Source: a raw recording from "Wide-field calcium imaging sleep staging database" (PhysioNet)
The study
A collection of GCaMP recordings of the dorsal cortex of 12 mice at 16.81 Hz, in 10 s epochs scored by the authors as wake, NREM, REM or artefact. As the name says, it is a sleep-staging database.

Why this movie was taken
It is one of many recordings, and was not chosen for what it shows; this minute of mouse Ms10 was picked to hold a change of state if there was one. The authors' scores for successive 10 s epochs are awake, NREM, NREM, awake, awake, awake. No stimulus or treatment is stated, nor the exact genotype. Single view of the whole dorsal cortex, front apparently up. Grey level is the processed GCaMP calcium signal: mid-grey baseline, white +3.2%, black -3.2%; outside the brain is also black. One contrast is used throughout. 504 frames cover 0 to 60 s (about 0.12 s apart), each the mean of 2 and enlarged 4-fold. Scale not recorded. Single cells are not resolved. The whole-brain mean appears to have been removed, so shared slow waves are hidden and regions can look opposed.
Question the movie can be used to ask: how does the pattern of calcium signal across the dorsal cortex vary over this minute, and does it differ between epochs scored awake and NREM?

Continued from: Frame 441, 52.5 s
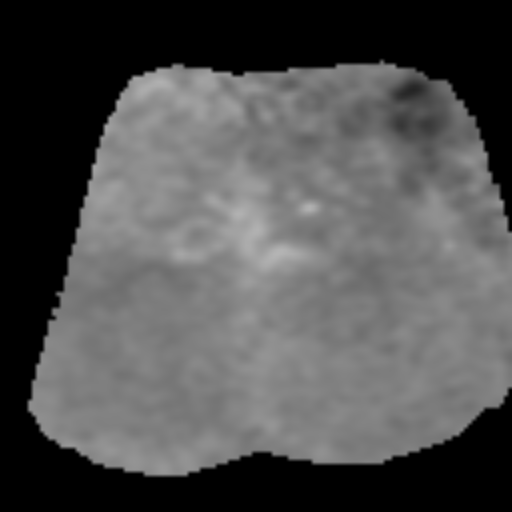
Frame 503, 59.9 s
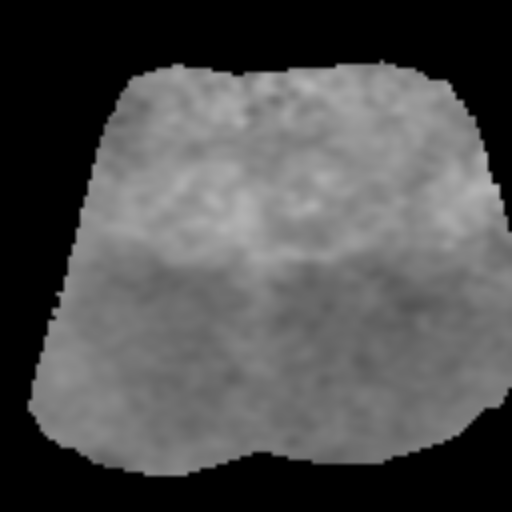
Sensorimotor and posteromedial cortex end the minute in another bilateral division, scored awake and shaped like those in NREM but only about half as strong, so this minute gives no reliable state signature; removed shared waves could still differ. Posteromedial cortex falls again by 53.1 s and 54.4 s, then stays mildly low, more in visual areas opposite the streak from 56.2 to 57.4 s. Changing thalamic or arousal drive could shift both the strength and symmetry of the division.

Sensorimotor cortex opposite the streak is already brightening by 58.4 s. The lateral dark patch opens at 58.7 s, is deepest near 59.1 s and is gone by about 59.5 s. Sensorimotor cortex brightens further on both sides as the patch deepens, peaks by 59.0 s and then fades, so it is declining by 59.9 s while the posterior quiet, now on the streak side too, remains. Another movement is plausible, with sensory feedback, displacement or both contributing to that peak.

Anterolateral frontal cortex on the streak side rebounds by 53.7 s, so its earlier dip was brief and need not mean lasting suppression. A thin dark line across medial frontal cortex at 53.7 to 55.0 s looks more vascular or displaced than neuronal.

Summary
Cortical areas vary their firing with movement, sensation, thalamic and callosal input, and neuromodulatory tone. Here GCaMP reports each area's pooled calcium relative to the rest of cortex. The main pattern is a recurring division: sensorimotor cortex is relatively active while posteromedial cortex, probably parietal and medial visual, is quieter on both sides. It waxes and wanes every 1 to 5 s, typically about 2.6 s, in NREM-scored cortex (strong at 17.8, 22.5 and 28.7 s) and awake (33.9, 36.9, 43.4 and 47.6 s), and weakens after 50 s. Abrupt dark patches in lateral cortex (1.7, 3.6, 4.7, 19.8, 25.8, 26.6, 31.1, 33.5, 35.2, 44.7, 45.6, 51.3 and 58.7 s) probably mark brain displacement during movement. At several of them the whole pattern jumps within about 0.12 s, and it also jumps at 9.2 and 14.7 s without a large patch, so displacement adds to the division at times. The smooth cycles from 38 to 44 s need no displacement. Blood probably contributes to the vessel-like branches near the midline; elsewhere, calcium-insensitive GFP shows changes near 1% at locomotion onset (PMC12119086). Whether this record was corrected for blood is not stated, though the Culver lab has done so elsewhere (PMC5648115).

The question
The movie answers this partly. It shows how the pattern varies: the division waxes and wanes over seconds, with changing strength and symmetry, and brief lateral and frontal events are superimposed. It does not show a reliable difference between states. The mean difference between sensorimotor and posteromedial cortex is slightly larger in the two NREM epochs (1.25 and 1.28%) than in the awake ones (0.90, 1.18, 1.02 and 0.66%), but the awake epoch just after NREM nearly matches them, and two comparison recordings with NREM, one from this mouse and one from another, show no consistent increase. Abrupt lateral patches occur in every epoch, at similar rates awake and in NREM here. One mouse, two NREM epochs, 10 s scoring and removal of the shared mean, which would hide global slow waves, cannot exclude a real difference.

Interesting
1. Posteromedial cortex falls and recovers nearly together on both sides (correlation 0.8), yet is usually lower opposite the streak. The remnant varies: opposite the streak at 26.5 s, but in lateral parietal cortex on the streak side at 44.6 and 48.8 s. Thalamic or cortical drive may be partly independent on each side, though unequal removal of the shared signal or blood could also do this. I am moderately sure of the asymmetry, less of its cause. Blood-corrected imaging with bilateral thalamic recordings could test it.

2. In streak-side lateral cortex, displacements are commonly followed by a bright rebound about 2 s later, and the same cycle appears in two other recordings of this mouse. It could be sensory aftermath, delayed blood flow or the brain settling. I am fairly sure of the sequence, but not its cause. Body video, EMG and a calcium-insensitive fluorophore control would separate these. By contrast, the sensorimotor rise before the 51.3 s displacement is no larger than ordinary swings, so it is weak evidence for motor preparation.

3. Anterolateral frontal cortex on the streak side is raised through most of the minute, in both states, sometimes with no streak (32.8 s). It also jumps with some displacements (1.7, 26.6 and 31.1 s) and often sinks about a second after them (34.8, 46.7 and 52.1 s). It could be an orofacial motor focus whose firing follows movement, or an edge or vessel effect; confidence in a neural source is low to moderate. Licking and whisker video, a calcium-insensitive fluorophore control and local silencing could separate these.

